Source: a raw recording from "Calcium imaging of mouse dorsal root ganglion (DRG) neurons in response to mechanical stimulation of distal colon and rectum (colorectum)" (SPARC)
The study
The authors harvest mouse colorectum with spinal nerves and T12 to S1 ganglia still attached, keep them in 32–34°C Krebs solution, and stimulate the colorectum mechanically (distension, mucosal shear) and then chemically, to characterise colorectal afferents and locate them among the ganglia.

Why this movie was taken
It is one recording of many, collected to survey which neurons respond to each stimulus. This is the S1 ganglion of a male mouse (14.8 weeks, saline group). The stimulus, read from the file name, is probably graded distension (steps from 15 to 60 mmHg); onset times are not recorded. VGLUT2 sensory neurons express GCaMP6f (brighter when calcium rises); only a small share of a ganglion's neurons serve the colon. Widefield. Top: fluorescence as deposited, reduced in size. Bottom: same field, aligned, showing each spot's rise over baseline relative to its surroundings (black none, white 6%), lightly smoothed; it hides field-wide changes, and movement, focus shifts or debris can light it up. Rings or crescents during shifts are probably dust on the optics. One frame in 12 of 2098 was kept, so brief events can be missed. No time stamps; complete recordings of this series last about 30 to 35 s. Scale not recorded.

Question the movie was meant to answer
Do any neurons in this ganglion change their calcium signal during the recording, and if so which and when?

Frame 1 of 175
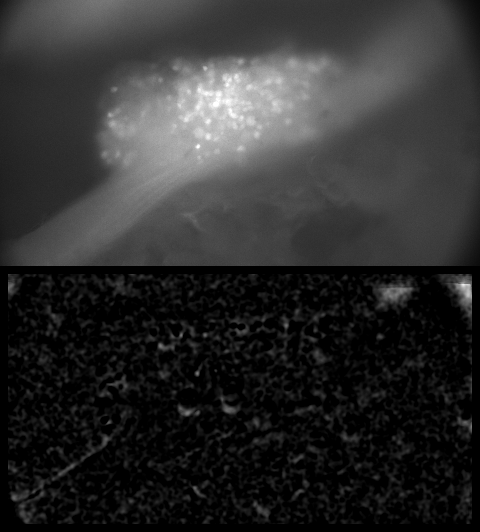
The S1 ganglion houses the cell bodies of sensory neurons, each with one axon that splits, sending a branch to the periphery and another to the spinal cord. They crowd the swollen body as bright round somata, with fibre bundles running into the nerve at one end and a paler trunk leaving the other; which end is the central root cannot be told here. VGLUT2 neurons, the glutamatergic majority of DRG cells, carry GCaMP6f. When the colorectum is distended, stretch should open mechanosensitive channels in the afferent endings, and spikes travelling up the axon can invade the soma, open voltage-gated calcium channels and brighten it. Graded pressure, if that is the stimulus, would separate low-threshold from high-threshold afferents, and only a few cells should answer.

At this moment the ganglion looks to be at rest. Somata differ in steady brightness, which probably reflects GCaMP6f expression, resting calcium and depth, and so does not identify active cells. In the rise map no neuron stands out as a filled, soma-sized spot. The two crescents at the ganglion's lower margin and the line along the nerve edge fit dust or slight tissue displacement better than calcium entry, and the corner glows lie off the neurons.

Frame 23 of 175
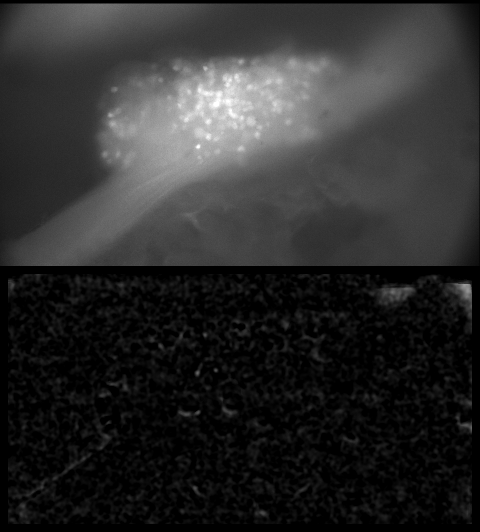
The S1 neurons stay quiet through this stretch, roughly the first four and a half seconds if the recording has the usual length, but the ganglion has probably just felt a first pull. It lies still for almost four seconds, then from about frame 20 slides by roughly half a soma width in about 0.6 s. No soma brightens as a filled spot in the rise map. The faint signal in the ganglion's upper part outlines the somata and leaves their interiors dark, and it weakens together with the marginal crescents and the nerve-edge line as the image border shifts. Cells and non-neuronal edges fading together means tissue leaving its resting position, not calcium leaving neurons.

Distension is the likely cause, though no pressure trace shows it. In a second distension recording of this ganglion the tissue starts moving at almost the same time, and in its mucosal-shear recording it makes no such slide. In a published version of this preparation, pressure is applied as four 5 s steps from 15 to 60 mmHg (PMC6513768). A low first step should recruit only low-threshold afferents, and none shows yet.

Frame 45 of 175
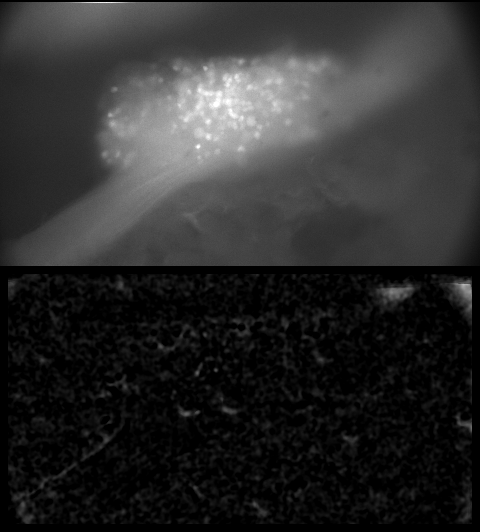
The S1 neurons show no calcium response while the ganglion is held off its resting position for about five seconds and then let go, roughly nine seconds in if the recording has the usual length. The slide that began near frame 20 settles at a little under one soma width, stays almost level to about frame 43, and reverses in the last two sampled frames. Outlines around somata, the nerve-edge line and the marginal crescents strengthen together then, because the tissue is returning to where it started. Spikes from a few colonic afferents would not light up nerve edges and non-neuronal spots at the same moment.

A flat hold of this length fits a 5 s pressure step pulling through the attached nerve better than bath flow or vibration, although the pressure itself is not recorded. Low-threshold afferents should answer even the first step; in an L6 ganglion of this series, a few somata fill and stay raised by about 1–3% through each step. Here none does. Silent somata do not prove silent axons, since sparse spikes may raise somatic calcium too little to show.

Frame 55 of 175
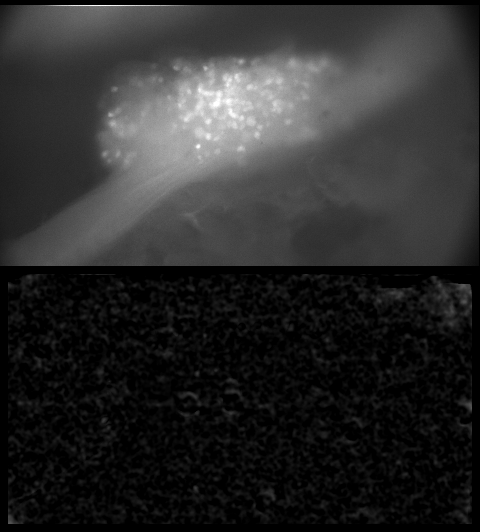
The S1 neurons remain without a visible calcium response, roughly ten to eleven seconds in if the recording has the usual length, while the ganglion rests and is then pulled again. It returns to its starting position and lies there for about a second. From frame 52 it slides back the other way within about 0.6 s, ending about one soma width from rest and slightly beyond the earlier hold. The outlines around the somata, the nerve-edge line and the corner glows weaken together as it leaves rest, and no soma fills in. GCaMP6f in active cell bodies would brighten within the somata and fade cell by cell.

The two marginal crescents become faint, broken rings with arcs on their opposite sides. That favours dust fixed in the optics, with the tissue sliding past it, over anything in the ganglion.

A hold, a short rest and a second, larger pull is the pattern expected of stepped distension, and a second distension recording of this ganglion moves at nearly the same frame. The neurons do not report the new step.

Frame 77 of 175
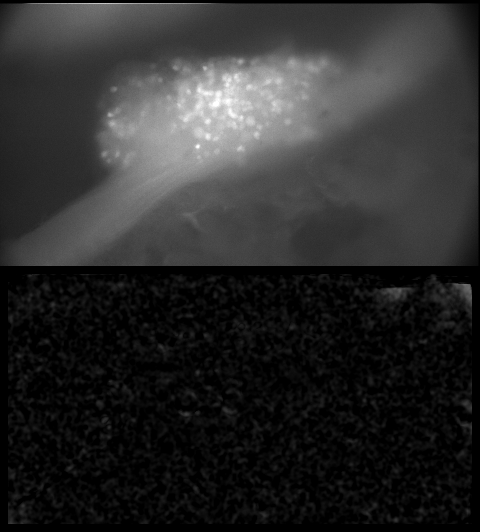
The S1 neurons still give no convincing calcium response, now about 13 to 15 seconds in if the recording has the usual length, while the ganglion is held about one soma width off rest and then released. The hold, counted from frame 52, lasts about five seconds, and the tissue creeps slightly further throughout it. The one signal worth checking comes from somata at the ganglion's free end, beside the nerve exit. Small specks strengthen there over roughly three seconds, then vanish within less than a second as the tissue starts back.

The cell cores brighten by several percent while the tissue just around them hardly changes, several neighbours do so together, and their outlines become crisper. These are probably cells coming into better focus as the pull tilts or lifts the ganglion, and they strengthen and vanish with the dust arcs at the lower margin.

The timing again fits a 5 s distension step. A slowly adapting afferent could also rise through a step and fall at its end, so a weak response in those end somata could still be hidden under the focus change.

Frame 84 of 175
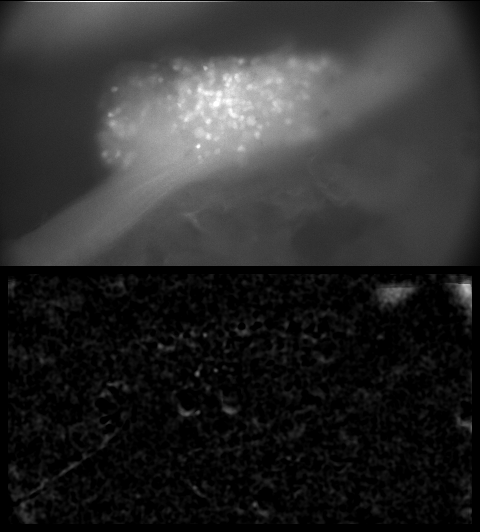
The S1 neurons still show no calcium response, about 15 to 17 seconds in if the recording has the usual length, while the ganglion returns to its resting position and lies there. The return takes about half a second. Soma outlines, the nerve-edge line and the dust crescents reappear together, strengthen over the first two or three sampled steps, stay level for about a second, and ease slightly at the end.

The candidates worth checking are two specks among the brightest somata in mid-ganglion. They are smaller than a cell body and rise with the outlines, whereas calcium entering through voltage-gated channels should fill a soma on its own schedule. They mark this resting state and are probably sharp-edged bright cells seen slightly off their reference position or focus.

The same resting pattern has now followed two held shifts of about five seconds, the second larger than the first. Stepped distension pulling on the nerve would do this; bath flow or spontaneous contraction would hardly keep such even timing. No afferent visibly reports the steps so far.

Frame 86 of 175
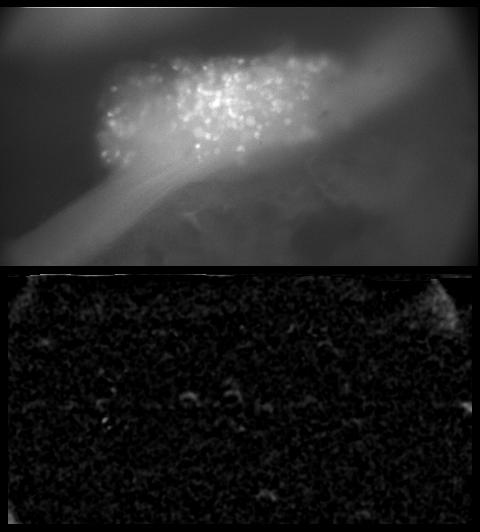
The S1 neurons show no calcium response as the ganglion is pulled from rest again, sliding more than one soma width in roughly 0.4 s, if the recording has the usual length. Midway, the soma outlines and the two mid-ganglion specks almost vanish, leaving the somata dark. This gives a clear view past the motion, and no afferent is visibly raised above its surroundings at that instant, though a rise of a percent or so could be missed.

As the slide continues, the dust arcs reappear on their opposite sides and small specks return among the bright somata at the free end, beside the nerve. Those cells lit up before under the same arc pattern, so their signal probably follows the displacement and its focus change and not calcium entry.

This is the third such pull. It starts about 6.5 s after the second, the same spacing as between the first two, and moves the tissue faster and further. A third, higher distension step is the likeliest cause, and a repeat distension recording of this ganglion moves at nearly the same time.

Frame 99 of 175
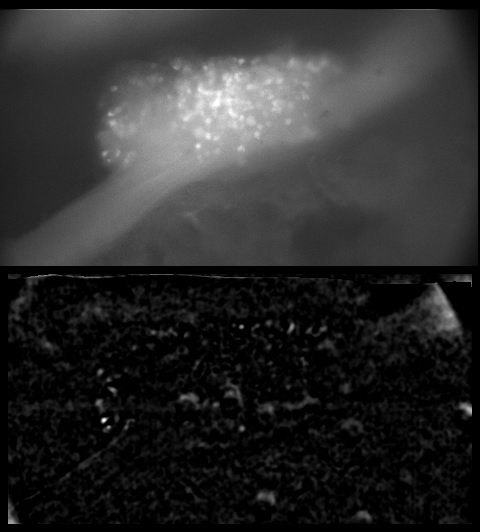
The S1 neurons show no convincing calcium response over these two to three seconds (about 16 to 20 s in, if the recording has the usual length), while the ganglion is held on its displaced side. The fast part of the move is over within about 0.4 s, and the tissue then creeps further, toward two soma widths from rest. The dust arcs, the specks at the free end and a row of short marks among the somata along the upper margin persist together and strengthen with the creep. A faint line along the nerve's edge joins them late, so the nerve is probably shifting too.

The brightest free-end speck is the best candidate for a neuron, because an afferent firing through a sustained distension could also stay raised. But the cell's core brightens while its surroundings do not, neighbours along both margins sharpen with it, and it follows the tissue's creep. Focus is the likelier cause, with a weak response possibly hidden beneath.

A quick move followed by slow creep is what a viscoelastic gut and nerve should do under a constant pressure step.

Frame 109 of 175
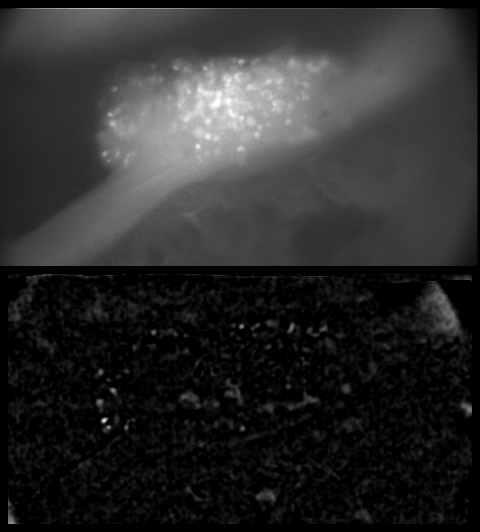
The S1 neurons show no convincing calcium response over these roughly two seconds (about 17 to 22 s in, if the recording has the usual length), and the ganglion stays about two soma widths off rest until the last sampled step, when it starts back. The marks at the free end and along the upper margin keep their places, with none expanding to fill a soma. A faint line now also traces the ganglion's lower edge, as expected if the whole tissue is held off its reference position.

In the last frame the dust arcs and corner glow weaken first, while the brightest free-end specks hold nearly steady. That small mismatch keeps a weak, sustained afferent response possible there, but uneven movement or focus across the ganglion explains it as well. A small round spot beside the lower margin, near the paler trunk, becomes clearer and persists. No distinct soma lies there, so dust is likelier than a neuron.

The hold has again lasted just under five seconds before release begins, which fits a third distension step that no visible neuron reports.

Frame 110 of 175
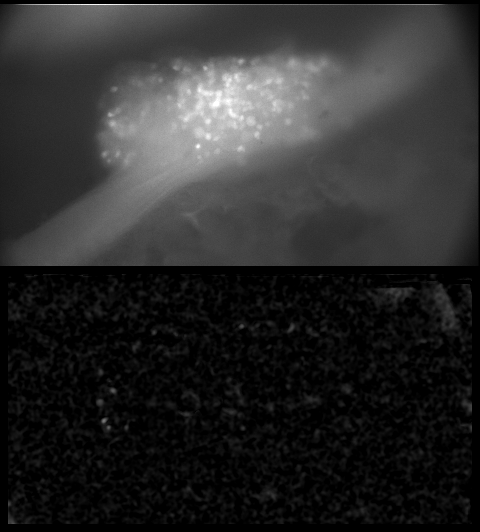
The S1 neurons still show no calcium response, and the ganglion gives up about half of its remaining displacement, nearly one soma width, within one sampled step of about 0.2 s (some 19 to 22 s in, if the recording has the usual length). The image border jumps as the marks along the upper margin, the faint lower-edge line and the dust arcs all fade together. GCaMP6f in active somata would decay cell by cell, so this shared collapse is tissue sliding back toward rest.

The free-end specks lose much of their brightness in the same step, which weakens the case I left open for a sustained afferent response there. A few stay faintly raised while most other marks sink near background, so a small signal is not excluded, though incomplete return of that end is likelier. The round spot near the paler trunk dims too, again favouring contrast over a neuron.

This release follows about five seconds of hold, like the earlier ones, so it probably marks the gut being let down between pressure steps.

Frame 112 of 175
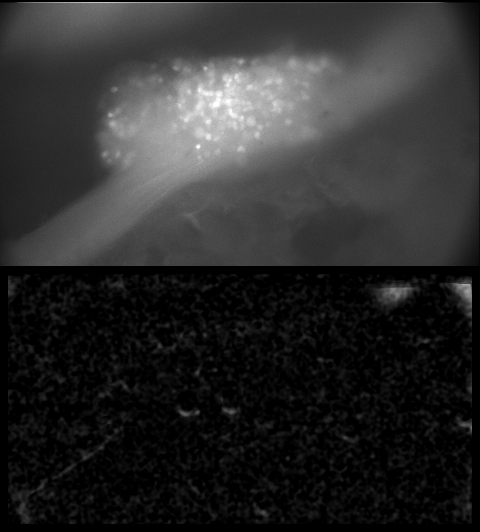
The S1 neurons still show no calcium response as the ganglion settles back toward its resting position over about 0.4 s (still some 19 to 22 s in, if the recording has the usual length). The return is slowing: after the large jump just before, each sampled step now recovers only about a fifth of a soma width. The dust crescents reappear on their resting side in the first step and strengthen in the second, the nerve-edge line follows, and no soma fills in.

The last free-end specks disappear in the first step. After sustained firing, somatic calcium and GCaMP6f would usually take longer to recover, and not in time with the dust. This supports incomplete return as the reason they lingered, and leaves little case for an afferent response there.

The side being reached is the one where the ganglion lay before any pull, so this is simple unloading with elastic recoil. A fast drop followed by a slower tail is what stretched gut and nerve should do when pressure is released.

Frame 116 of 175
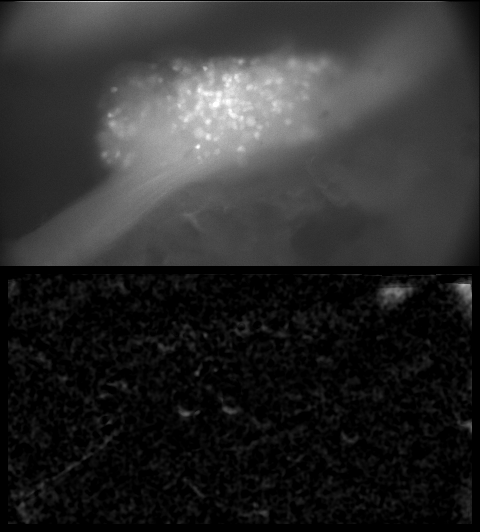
The S1 neurons show no calcium response over this stretch of less than a second (about 20 to 23 s in, if the recording has the usual length), and the ganglion lies close to its resting position. Over the first 0.4 s or so, faint outlines return around the upper somata with their interiors still dark, as the tissue completes its recoil. In the last frame they ease slightly as the nerve-edge line and dust crescents weaken. Calcium entering a firing afferent would fill its soma, so these are marks of position and focus.

A small speck among the brightest mid-ganglion somata is faintly visible throughout. It appears whenever the tissue is at rest and stays smaller than a cell body, which favours a bright edge over a neuron.

The rest since the last release has lasted a little over a second, like the earlier pauses. If this is the gap between pressure steps, the neurons are also silent after the stretch ends, with no delayed or rebound response visible.

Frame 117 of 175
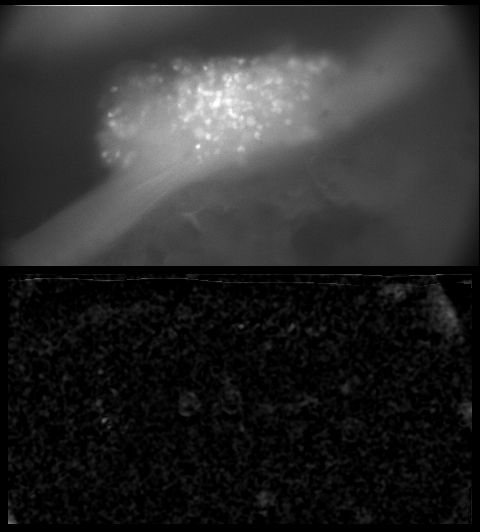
The S1 neurons still show no calcium response as the ganglion is pulled off rest for a fourth time, sliding nearly one soma width within one sampled step, about 0.2 s (some 20 to 24 s in, if the recording has the usual length). The nerve-edge line disappears, the dust crescents turn into faint, nearly complete rings, and small specks return among the bright somata at the free end as the image border jumps.

Those specks have come back with every recent pull in this direction, each time smaller than a cell body, which further favours a focus change over afferent firing. The mid-ganglion speck vanishes in the same step, faster than calcium usually clears from a soma.

The pull begins about 6.5 s after the previous one began, the spacing seen between all the earlier pulls. Such regular timing, with short rests between five-second holds, fits programmed pressure steps far better than gut contraction or a disturbed bath. If so, this is the onset of the highest step, when high-threshold afferents should join.

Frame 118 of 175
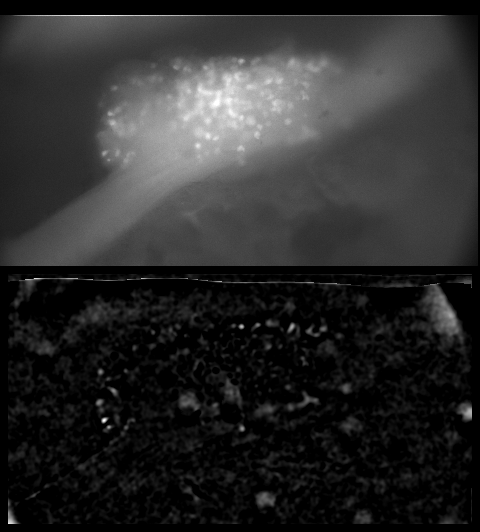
The S1 neurons show no clear calcium response, while the ganglion makes its fastest move so far, about two soma widths within one sampled step of about 0.2 s (some 20 to 24 s in, if the recording has the usual length). It is now about three soma widths from rest, well beyond any earlier hold. It also changes depth: somata at the free end and along the upper margin look crisper and mid-ganglion cells hazier. Sharper focus alone would brighten the small specks and arcs that now strengthen in those cells, so they are not evidence of firing.

The two dust rings at the lower margin become filled patches, one beside a dark patch. They could pass for active somata, but a dust shadow moved fully off its old place would look the same. The branched mark near the paler trunk is not soma-shaped and probably follows the tissue edge.

A pull this abrupt and large fits the strongest distension step, transmitted through the nerve. Its onset is when afferents should fire hardest, and also when motion hides most.

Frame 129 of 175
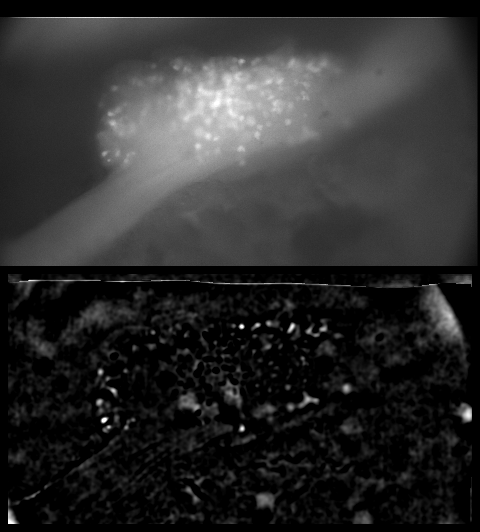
The S1 neurons show no convincing calcium response over these roughly two seconds (about 20 to 26 s in, if the recording has the usual length), while the ganglion is held far from rest and creeps slightly further. A mesh of faint outlines strengthens around mid-ganglion somata whose interiors stay dark. Cells drifting out of focus would spread light into the gaps between them like this; calcium entry would brighten the cell bodies themselves.

Fine parallel streaks also appear along the nerve with its edge line, probably fibre bundles displaced sideways rather than active axons. The free-end specks level off early, while the upper-margin specks, the mesh and the round spot near the paler trunk go on strengthening as the tissue creeps. No distinct soma lies at that round spot, so its rise with the others again argues for position and focus over firing.

A quick shift followed by slow creep suits a sustained pull from a distended gut. No soma shows a separate transient on top of it. A brief rise of a few percent should have stood out, but a weak plateau could remain hidden.

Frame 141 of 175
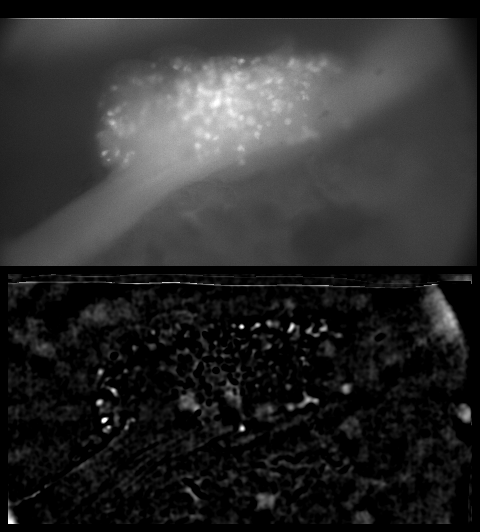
The S1 neurons show no new calcium response over these roughly two seconds (about 23 to 28 s in, if the recording has the usual length), and the ganglion stays more than three soma widths off rest, creeping only slightly. The free-end and upper-margin specks keep their shape and nearly their brightness, and the mesh between mid-ganglion somata stays dark-centred. No soma fills in, and none flickers on its own as separate bursts of spikes would make it do.

A steady level does not by itself exclude firing, because in other work pelvic muscular afferents adapt more slowly to maintained distension than splanchnic ones (PMC6288476). What argues against it is the pattern: many marginal cells sharpen together while central ones blur, as a change of focus would do.

The two filled patches at the lower margin are wider than a single soma, and similar patches persist off the ganglion, which strengthens the dust reading. If this hold is the highest pressure step, it is nearly five seconds old and no high-threshold afferent is visible. A weak plateau under the focus change is not excluded.

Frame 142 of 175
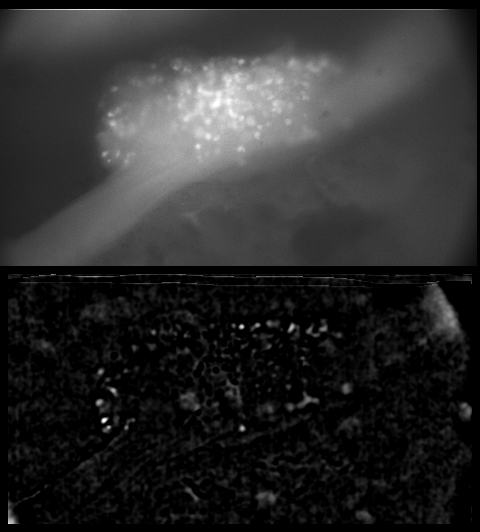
The S1 neurons show no new calcium response, while the ganglion gives up about half of its displacement, nearly two soma widths, within one sampled step of about 0.2 s (some 24 to 28 s in, if the recording has the usual length). The mesh between mid-ganglion somata and the streaks along the nerve fade most. The free-end and upper-margin specks, the branched mark near the paler trunk and the dust patches dim more modestly, all keeping their shapes as the image border jumps. Neurons clearing calcium would not fade together with patches off the ganglion, so this is the tissue returning in position and focus.

The mesh fading ahead of the specks fits mid-ganglion cells regaining focus at displacements where the margins still look sharp, as in the earlier, smaller holds. The few specks that stay bright could hide a weak sustained afferent response, but their unchanged shape favours leftover displacement.

This hold too has lasted about five seconds, so the release probably marks the end of the highest pressure step. No soma visibly responds to the unloading.

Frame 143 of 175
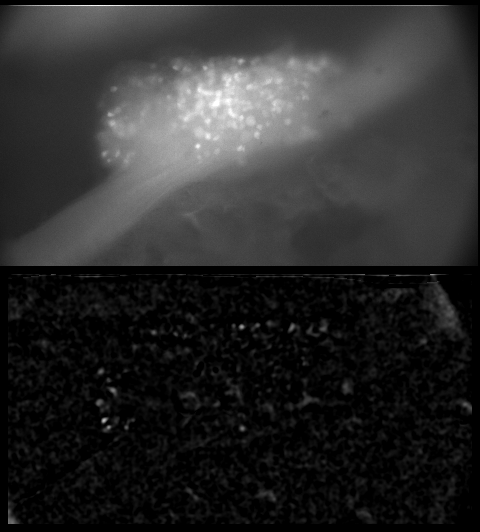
The S1 neurons still show no new calcium response, while the ganglion continues its return for a second sampled step, about 0.2 s (some 24 to 29 s in, if the recording has the usual length), and now lies about one soma width from rest. The mesh between mid-ganglion somata is almost gone, and those cell bodies look crisper in the fluorescence. This supports my earlier reading that the mesh was light spread by defocus rather than activity.

The free-end and upper-margin specks, the branched mark and the nerve streaks also dim again without changing shape, and the dust patches thin toward partial arcs as the image border jumps. Somatic GCaMP6f would rarely fall this far in a few tenths of a second, and not in step with dust, so the specks were probably mostly cells in sharper focus. The free end still lags slightly, leaving room for only a weak sustained response there.

The return slows as it proceeds, as expected of gut and nerve recoiling after a distension step is let off.

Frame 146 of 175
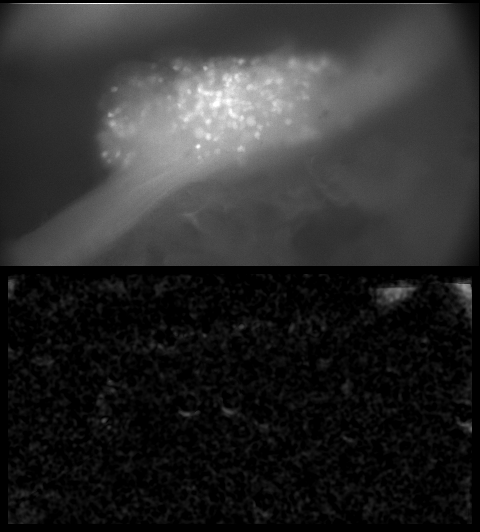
The S1 neurons show no calcium response as the ganglion nears its resting position over about half a second (some 25 to 29 s in, if the recording has the usual length). Most of the remaining move comes in the first two sampled steps, and the tissue stops about half a soma width short of where it began. The dust arcs become thin rings and then crescents on their resting side, while the upper-margin specks, the branched mark and the nerve streaks sink to near background.

The free-end specks fade through the same steps, leaving only traces. This graded fade is not by itself too fast for GCaMP6f, but its match with the dust reversal favours cells leaving sharp focus and further weakens the case for a sustained afferent response. With motion marks now small, no soma stands out filled, though a rise of about a percent could be missed.

The round spot near the paler trunk remains faintly visible, but no distinct soma lies there. The incomplete return suggests stretched gut or nerve that has not yet fully recoiled.

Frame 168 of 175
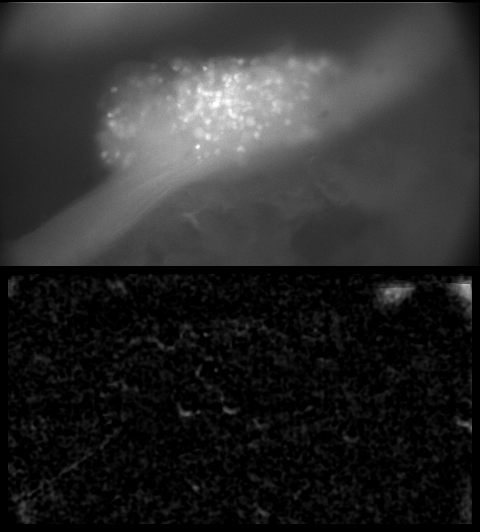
The S1 neurons show no calcium response over these roughly four seconds (some 25 to 34 s in, if the recording has the usual length), while the ganglion relaxes slowly toward the position it occupied at the start. The nerve-edge line returns first and strengthens over a second or two, then broken outlines build up among the upper and mid-ganglion somata, whose interiors stay dark. Afferents still firing after the stretch would fill individual cell bodies, so this order probably reflects slow sliding of nerve and ganglion together.

The last free-end traces are gone early on and do not return, leaving no sustained response visible there. The round spot near the paler trunk also fades, as expected of dust or tissue contrast.

No further pull comes, although the earlier pulls were only about 6.5 s apart. Gradual relaxation after the largest stretch suits a viscoelastic gut and nerve with the pressure off. With motion this small, a lasting response to the earlier distension should show, but a weak one could be missed.

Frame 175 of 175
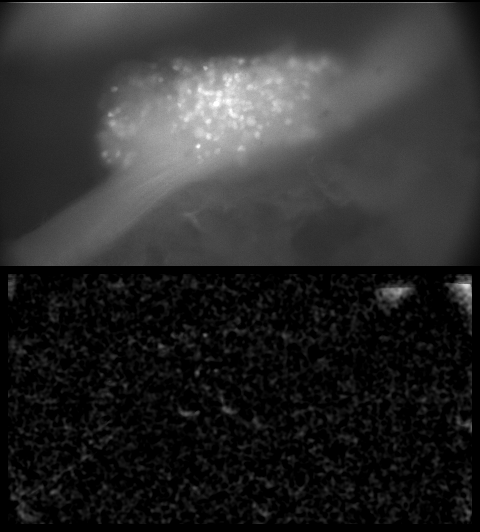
The S1 neurons end the recording, roughly its last one and a half seconds, without a visible calcium response, and the ganglion stays slightly short of its starting position. The nerve-edge line, the outlines among the upper somata and the dust crescents change little. No soma fills in. The final frame is grainier all over, probably because less smoothing is possible at the end, so its scattered dots are not cells firing. The small mid-ganglion specks keep their places, as expected of bright edges.

Across the movie, then, no neuron shows a convincing, soma-filling rise, although the ganglion was pulled four times, each time further, at the timing expected of graded distension. Distension-responsive neurons do exist in S1, but of 791 colorectal afferents recorded this way in other work only 8.3% lay there, against about 91% in L6 (PMC6513768). Silence here could mean that none lies in this focal plane, that firing was too sparse to raise somatic calcium visibly, or that responses were brief or hidden by the focus change.

